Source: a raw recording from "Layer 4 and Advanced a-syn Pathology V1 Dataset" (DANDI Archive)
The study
Alpha-synuclein preformed fibrils, which seed Lewy-like aggregates, were injected into mouse primary visual cortex (V1). Neuronal calcium was then imaged in vivo, in layer 4 (Scnn1a-Cre:GCaMP8s mice, 3-6 months later) and at an advanced stage (Thy1-jRGECO1a mice, 11-13 months).

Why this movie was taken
It is one of many runs, not chosen for its content. Live Thy1-jRGECO1a mouse 1159, V1, 13 months after injection; the file does not say whether it got fibrils or was a control. Two-photon imaging of jRGECO1a, a red calcium indicator in excitatory neurons that brightens when they fire and does not label aggregates. The session is labelled DG (03), read as drifting gratings; stimulus times are not stored. Left: fluorescence, fixed contrast. Right: dF/F in the same field against each pixel's 30th percentile in this clip, 0% (black) to +30% (white); fine speckle is noise, embossed edges are motion. Raw frames 191-790 of 1500 (10 Hz), 4 averaged per frame: 150 frames, 0.4 s apart, 0-59.6 s. Frames were rigidly aligned (up to 7 px) and smoothed in time and space, so brief events are blurred. Bleaching is uncorrected. Scale not recorded; the view may be rotated or mirrored.

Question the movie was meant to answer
What calcium activity, if any, appears in this V1 field during a visual stimulation run, and where and when?

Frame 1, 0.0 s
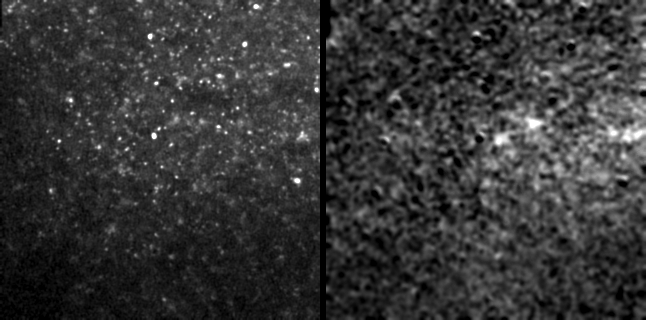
Excitatory neurons of visual cortex, probably pyramidal cells, are being read through jRGECO1a. When such a cell fires, voltage-gated channels admit calcium, the sensor binds it and brightens, and pumps and buffers then clear it over a fraction of a second to seconds. In healthy mouse V1, drifting gratings drive sparse, orientation-tuned cells within a mesh of axons and dendrites, the neuropil. The wider study asks whether long-standing alpha-synuclein aggregates alter this activity; this animal's treatment is unknown and aggregates are not labelled.

At the start, a few sites already sit above their own baseline: two neighbouring compact patches, about soma-sized, and a cluster at the field's edge, close to +30%. They are probably active cell bodies, though one frame cannot show when they began firing. The tissue around and between them is weakly raised, suggesting shared neuropil activity, with out-of-focus cells or slow bleaching as alternatives.

The many sharp, bright puncta in the fluorescence image mostly lack matching dF/F increases; many appear dark or embossed, as slight movement would produce. They are therefore poor evidence of firing, and in an old mouse may be lipofuscin or sensor trapped in lysosomes, which is known for jRGECO1a.

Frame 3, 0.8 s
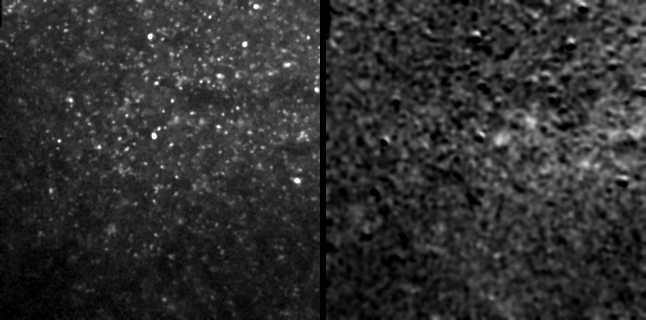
The active neurons are coming down from their calcium transients: firing has probably stopped or slowed, and pumps and buffers are clearing calcium from the sensor. The two neighbouring soma-sized sites and the edge cluster fade steadily at 0.4 and 0.8 s without moving, as expected for cells whose firing peaked at or before the start of the clip. This strengthens the reading of them as active cell bodies. The brighter of the pair loses more signal and ends slightly dimmer than its neighbour, so the two probably differ in calcium load or late firing.

The diffuse signal around them weakens too. Bleaching is too slow to explain much of a drop within a second, so shared neuropil activity or out-of-focus cells now fit better. A faint spot between the pair and the edge cluster, slightly deeper into the dimmer tissue, stands out at 0.4 and 0.8 s, but it is too weak to call a new response. Without stimulus times, this decline cannot be tied to a grating ending.

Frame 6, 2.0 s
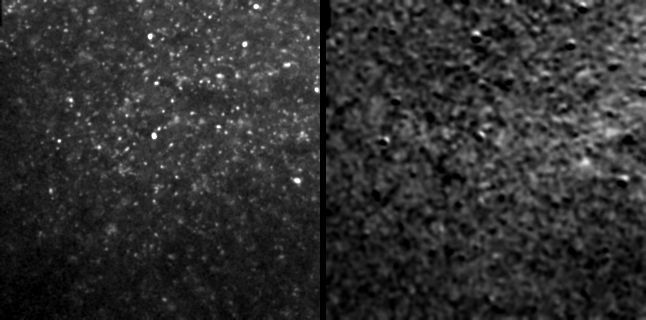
Neuropil activity probably rises briefly and falls again, while activity among individual neurons shifts from one small set to another. Diffuse dF/F climbs at 1.2 and 1.6 s, most strongly toward the edge beside the earlier cluster, then drops by 2.0 s. Shared input to many axons and dendrites could do this. Stray stimulus light fits less well, because it should raise dF/F most in the dimmest tissue, and a focus change is unlikely, because the puncta stay equally sharp and in place.

The edge cluster does not join the rise. It overlies an irregular clump of bright puncta that dims as the surrounding tissue brightens, so by 1.2 s it is a dark patch, probably a local signal that has been cleared.

The original pair holds up through the diffuse rise. By 2.0 s one member is only slightly above its surroundings while the other keeps about half its local signal, so calcium clears at different rates or one cell fires longer. The faint spot between the pair and the edge cluster strengthens through 1.6 s and still stands out after the background falls, so the earlier doubtful response is now probably a locally active cell body or dendrite. A weaker patch nearer the edge also remains.

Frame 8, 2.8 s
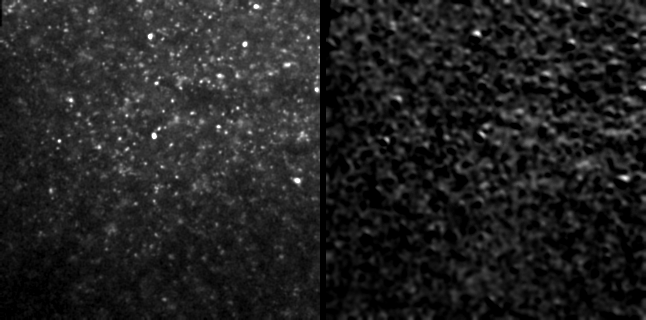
The field settles into a quiet state as shared neuropil activity probably subsides and calcium is cleared from axons and dendrites. Diffuse dF/F drops almost everywhere between 2.0 and 2.4 s, most toward the edge beside the earlier cluster, then changes little by 2.8 s, leaving much of the tissue near or below its 30th-percentile baseline. A fast fall followed by a plateau fits input that stopped together across many processes. The puncta hold their position and sharpness through the drop, so movement or refocusing is not needed to explain it; their embossed rims reflect a small, steady offset from the clip's average position, and show more clearly once the diffuse signal is gone.

The probable active cell body or dendrite between the original pair and the edge cluster dims too, but stays above its surroundings at 2.8 s. The patch nearer the edge shrinks to a weak streak. Both are probably residual calcium rather than renewed firing. No new soma-sized response appears, and the surviving sharp spots sit on puncta with dark rims, which marks them as offset rather than activity.

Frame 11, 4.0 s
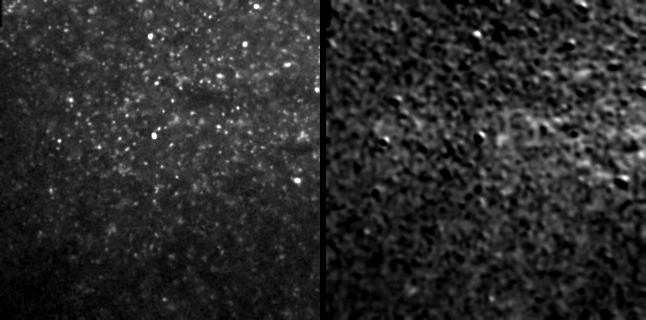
Neuropil activity probably builds again, so the quiet state was only a lull of about a second. Diffuse dF/F rises at every step from 2.8 to 4.0 s, most strongly in the tissue toward the edge, then more weakly across most of the field. A graded, widespread rise fits shared synaptic input adding calcium to many axons and dendrites, but it cannot be tied to a grating onset.

Several compact sites light up within it. The original pair reactivates from 3.6 s. A soma-sized site in the bright tissue and another right at the field edge stand out by 4.0 s, and a site far from that edge brightens too. These are probably separate cells or dendrites answering the same input, because each rises above its own surroundings at a fixed place. The lingering site beside the pair rises only with its background, so it shows no clear new firing.

The puncta keep their sharpness and position, so refocusing does not account for the rise. The embossing is the steady offset seen before.

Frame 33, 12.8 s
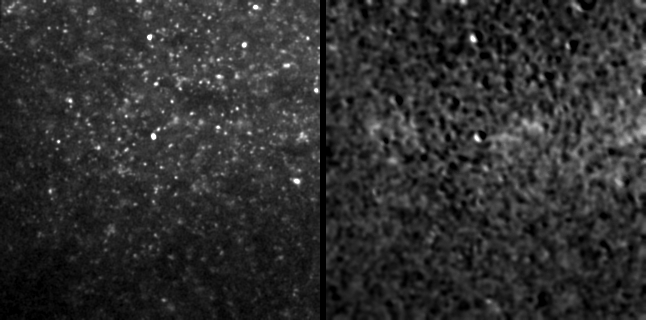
Excitatory neurons probably pass through two shared bouts, each followed by a lull, and by 12.8 s a third is building. Diffuse dF/F peaks at 5.2-5.6 s, strongest toward the edge, with compact responses in the bright tissue, at the far site and in the dim tissue. It falls to a low near 6.8 s. Puncta sharpness does not change in that fall, which favours falling calcium.

Compact sites lead the second bout. The original pair reactivates from 7.6 s and the far site from 8.4 s, while diffuse dF/F is still modest. The whole field then climbs to 9.6 s, as the edge site brightens too. This order fits locally active cells joined by widespread input to axons and dendrites.

The rise collapses by 10.4 s, exposing two soma-sized patches, the lingering site and one deeper in the dim tissue, that fade almost completely by 11.2 s, consistent with calcium clearance. The tissue shifts by a little under one pixel across this drop and embossing reverses, so movement probably contributes here.

Recovery is gradual from 11.2 s, with the far site, the edge cluster and one of the pair weakly raised by 12.8 s. Peaks about 4 s apart could follow gratings or arousal; neither is recorded here.

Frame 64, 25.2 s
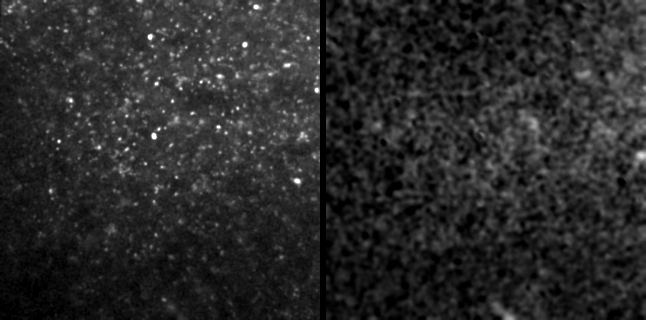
Excitatory neurons probably repeat the same sequence three times and begin a fourth. Diffuse dF/F peaks near 13.2, 17.2 and 21.2 s, with lows between, so shared bouts keep returning about every 4 s. The active cells differ: a site in the bright tissue flares at 13.6-14.4 s; at 17.6 s the field-edge site and a neighbour of the far site are strongest; at 21.2 and 21.6 s the edge, bright-tissue and far sites are all bright, and they fade together by 22.4 s.

Some cells fire outside the main bouts. The edge cluster brightens near 16.0 s, the far site near 20.0 s, and both at 24.0-24.4 s, while the neuropil around them is still low. The input therefore probably has a weaker, earlier component that recruits particular cells.

The puncta are far brighter than the tissue around them but rise and fall by no more than that tissue does. Lost laser light or blood absorption should scale both alike, so falling neuropil calcium fits better. Position and sharpness barely change in these falls, so refocusing is unlikely too.

By 25.2 s the edge site is bright again, and a crescent, possibly somatic cytoplasm around a dark nucleus, marks the bright-tissue site. An elongated structure, probably a dendrite, brightens in the dim tissue.

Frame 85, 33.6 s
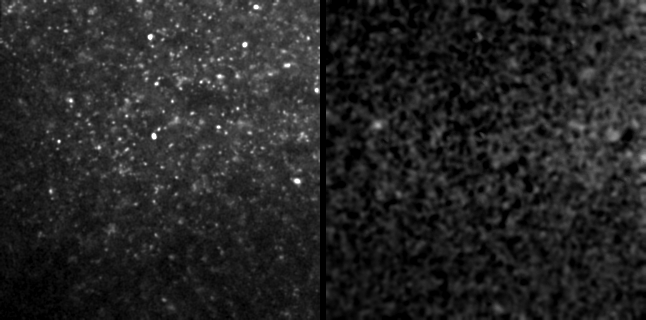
Excitatory neurons probably go through the same sequence three more times: a shared bout, a steep loss of calcium signal, then gradual reactivation. Diffuse dF/F peaks at 25.6 s, with the edge and bright-tissue sites strong, again at 29.6 s, and more weakly at 33.6 s. At 29.6 s strong compact responses mark the field edge and the far site, and a new interior site, between the original pair and the edge cluster, begins to respond. The far site is already bright at 28.8 s, before the neuropil rises.

At 30.0 s the edge and far sites are still bright although the surrounding signal has dropped; they then fade, leaving nearly the whole field at or below baseline by 31.2 s. Compact signals outlasting the diffuse fall could reflect later firing or slower clearance in those cells. The tissue hardly moves or blurs in this fall, so falling calcium is the better explanation.

A weak rise near 32 s, with the edge cluster raised first, precedes the next bout. By 32.8 s the far site brightens again with a neighbour, and by 33.2 s neuropil rises most toward the edge. At 33.6 s the neighbour has faded, and the earlier crescent and probable dendrite are only weakly raised, so the participating cells vary. The dark spot near the edge is the edge cluster, which again stays low during a main bout.

Lows near 23, 27 and 31 s keep the spacing at about 4 s, but stimulus locking remains untested.

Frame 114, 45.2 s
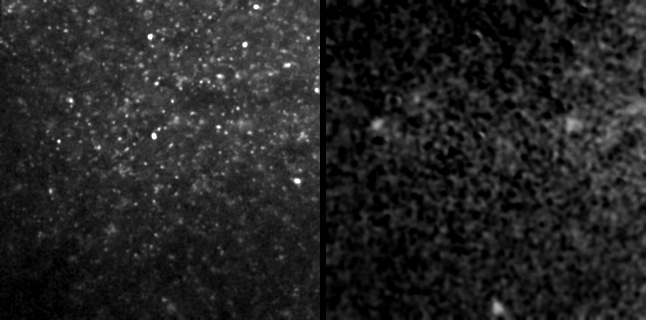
Excitatory neurons probably go through two more shared bouts, each with abrupt fall and gradual reactivation, in overlapping but changed sets of cells. Before the first, the far site, interior site and a dim-tissue site, the earlier probable dendrite, brighten at 36.0-36.4 s while neuropil is still low. Diffuse dF/F then peaks at 37.6 s, with the edge, interior and bright-tissue sites joining, and falls by 38.8 s. The edge and dim-tissue sites are active early again at 39.6-40.4 s, before neuropil rises.

At 41.2 and 41.6 s neuropil dF/F is high, and compact responses mark the edge, interior, far and dim-tissue sites, the last much stronger than at 33.6 s. By 42.4 s nearly everything is below baseline except a weak far site. The edge site loses nearly all of a rise of about 29% within 0.8 s, which the sensor can follow: half-decay after grating responses was about 0.11-0.18 s in anaesthetised Thy1-jRGECO1a mice [PMC6181368]. The tissue moves by only about a fifth of a pixel, so a stop in firing and calcium clearance can explain the fall.

Neuropil recovers slowly from 43.2 s. By 44.8 s the interior, far and dim-tissue sites return, strengthening by 45.2 s without a strong edge response, so reactivation is cell-specific.

The roughly 4 s cycle persists and is perhaps grating-paced, but arousal or stimulus-linked movement could share that rhythm.

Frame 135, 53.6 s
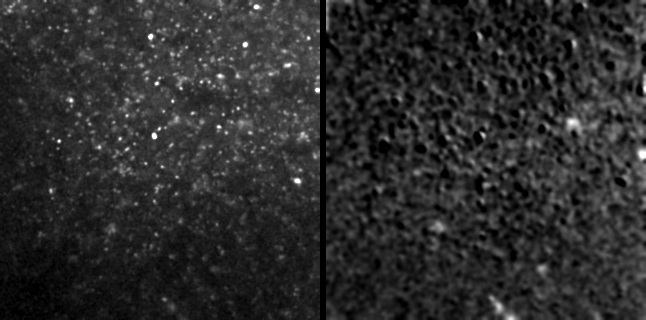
Excitatory neurons probably complete one shared bout, pass through another and enter a third, with brain movement clearly overlapping the middle one. At 45.6 s neuropil peaks with the far, interior, dim-tissue and bright-tissue sites active and the edge site weak; all fall by 46.8 s. The dim-tissue site then fires alone at 47.2-48.0 s while neuropil is low.

Between 48.8 and 50 s the puncta smear into streaks, so displacement within the averaging window contaminates the peak at 49.6 s and the following drop. The diffuse rise still comes about 4 s after the last, so it is probably not movement alone. Nearly all tissue is low from 50.4 to 52.4 s. The puncta are largely sharp again by 51.2 s, so a lasting focus shift is unlikely, and lower neuropil calcium fits this lull as it fits the earlier ones.

The interior site is active at 51.2 and 51.6 s while neuropil stays low, so its signal partly separates from the shared rhythm. Neuropil rebounds sharply between 52.8 and 53.2 s, most toward the edge, with the edge site strong. By 53.6 s the interior site is strong, a probable dendrite brightens in the dim tissue, and another response falls on a faint cell body there, while the far site is silent. The active set has changed again. Bright spots on the field border are less secure, since alignment affects them.

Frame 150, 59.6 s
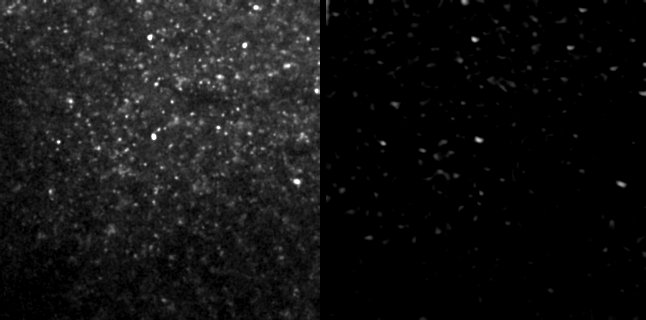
Excitatory neurons probably go through another, weaker shared bout, and the clip ends in a deep lull. Neuropil dF/F is already low at 55.6 s, though less so than at the end, and stays low through 56.8 s. It rises abruptly at 57.2 s, most toward the edge, then collapses between 57.6 and 58.4 s. This extra low, between those near 51 and 59 s, supports the suspected cycle of about 4 s, but not its cause.

The edge site brightens at 56.0-56.4 s, before the shared rise, dips, then returns with it. The far site, silent at 53.6 s, appears at 57.2-57.6 s and outlasts the edge site before fading, while the interior site rises only weakly. The active set therefore changes again.

By 59.6 s no soma-sized response remains. This low is deeper than the earlier ones, and here the puncta themselves dim along with the tissue, as the tissue shifts slightly. A general optical change, such as movement, refocusing or blood absorption, therefore probably deepens it beyond the usual fall in calcium; the spots that persist are offset edges of puncta, not activity.

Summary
Excitatory V1 neurons admit calcium when they fire; jRGECO1a brightens, then dims as calcium is cleared. Here compact sites, probably somata or dendrites, brighten within a wider neuropil signal that rises and falls with a period of 4.0 s across the whole field. Diffuse peaks come at 1.6, 5.2, 9.6, 13.2, 17.2, 21.2, 25.6, 29.6, 33.6, 37.6, 41.6, 45.6, 49.6, 53.2 and 57.6 s. In most cycles a weaker rise comes about 1.6 s before the main peak.

Membership varies. A neighbouring pair is active at the start and again until about 9.6 s. The edge site is strong in many bouts from 9.2 s but weak near 13.2 and 45.6 s. Far, bright-tissue, interior and dim-tissue sites join intermittently; all four are visible at 45.6 s. Several sites, including the edge, far, interior and dim-tissue sites, sometimes fire in the weaker early phase, while neuropil is low. By 59.6 s no soma-sized response remains. Most falls happen with little movement or blur. Movement clearly contaminates the bout around 49.6 s, probably contributes near 10 s, and an optical change probably deepens the final low. A slow decline, probably bleaching, lowers later values but cannot create the cycle.

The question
Largely answered for calcium activity. Soma-sized sites brighten and fade at fixed places, apart from the embossed puncta. The clearest frames are 0.0 s (neighbouring pair), 25.2-25.6 s (edge and bright-tissue sites, little embossing), 45.6 s (far, interior, bright-tissue and dim-tissue sites) and 53.6 s (interior site and probable dendrite). Diffuse activity is usually strongest toward the edge.

The cycle is unlikely to be a light artefact. Puncta rise only as much as the dimmer tissue around them, where a laser or blood-absorption change would scale both, and the rise differs about sevenfold across the field, where stray light would be even.

The stimulus schedule probably paces it. Grating runs of two other mice in this dataset show the same 4 s period, peaking within about 0.2 s of the same point counted from the start of the recording, whereas spontaneous runs of this mouse and another show no such locking. Another grating run of this mouse shows it only weakly. Stimulus times are missing, so onset, direction and tuning cannot be assigned, and stimulus-linked arousal or eye movement could contribute. The movie says nothing about alpha-synuclein, because treatment is unknown and aggregates are unlabelled.

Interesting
1. Neuropil follows a 4 s cycle with a weak early and a strong late phase. In healthy V1, neuropil responds to drifting gratings more reliably than nearby somata [PMC5519560], so a regular diffuse rhythm with changing cells fits visual drive. Onset and offset responses, or a still then moving grating, could give two phases. Confidence is high in the rhythm, moderate to high that the stimulus paces it, low in what each phase is. Test by aligning raw frames to stimulus, running and pupil records.

2. The edge site joins most later bouts, while other sites drop in and out. Near 39.6-40.4 and 56.0-56.4 s it rises in the early phase, as the far site does near 20 and 36 s and the interior site near 51.6 s, so it is not a unique leader. Different sites may prefer different directions or phases of a trial. Confidence is moderate for changing membership, low for tuning. Test by sorting motion-corrected, neuropil-subtracted traces by grating direction, with the edge site recentred.

3. Bright puncta persist throughout and add no calcium signal of their own. jRGECO1a accumulates as unresponsive puncta in lysosomes of V1 neurons [PMC4846379] and in Thy1-jRGECO1a lines [PMC6181368], so this is the likelier identity, with lipofuscin possible at this age. Confidence is high that they are poor activity markers, moderate in their identity. Test with spectral imaging, uninjected and sensor-negative mice of the same age, and LAMP1 and phospho-synuclein staining.

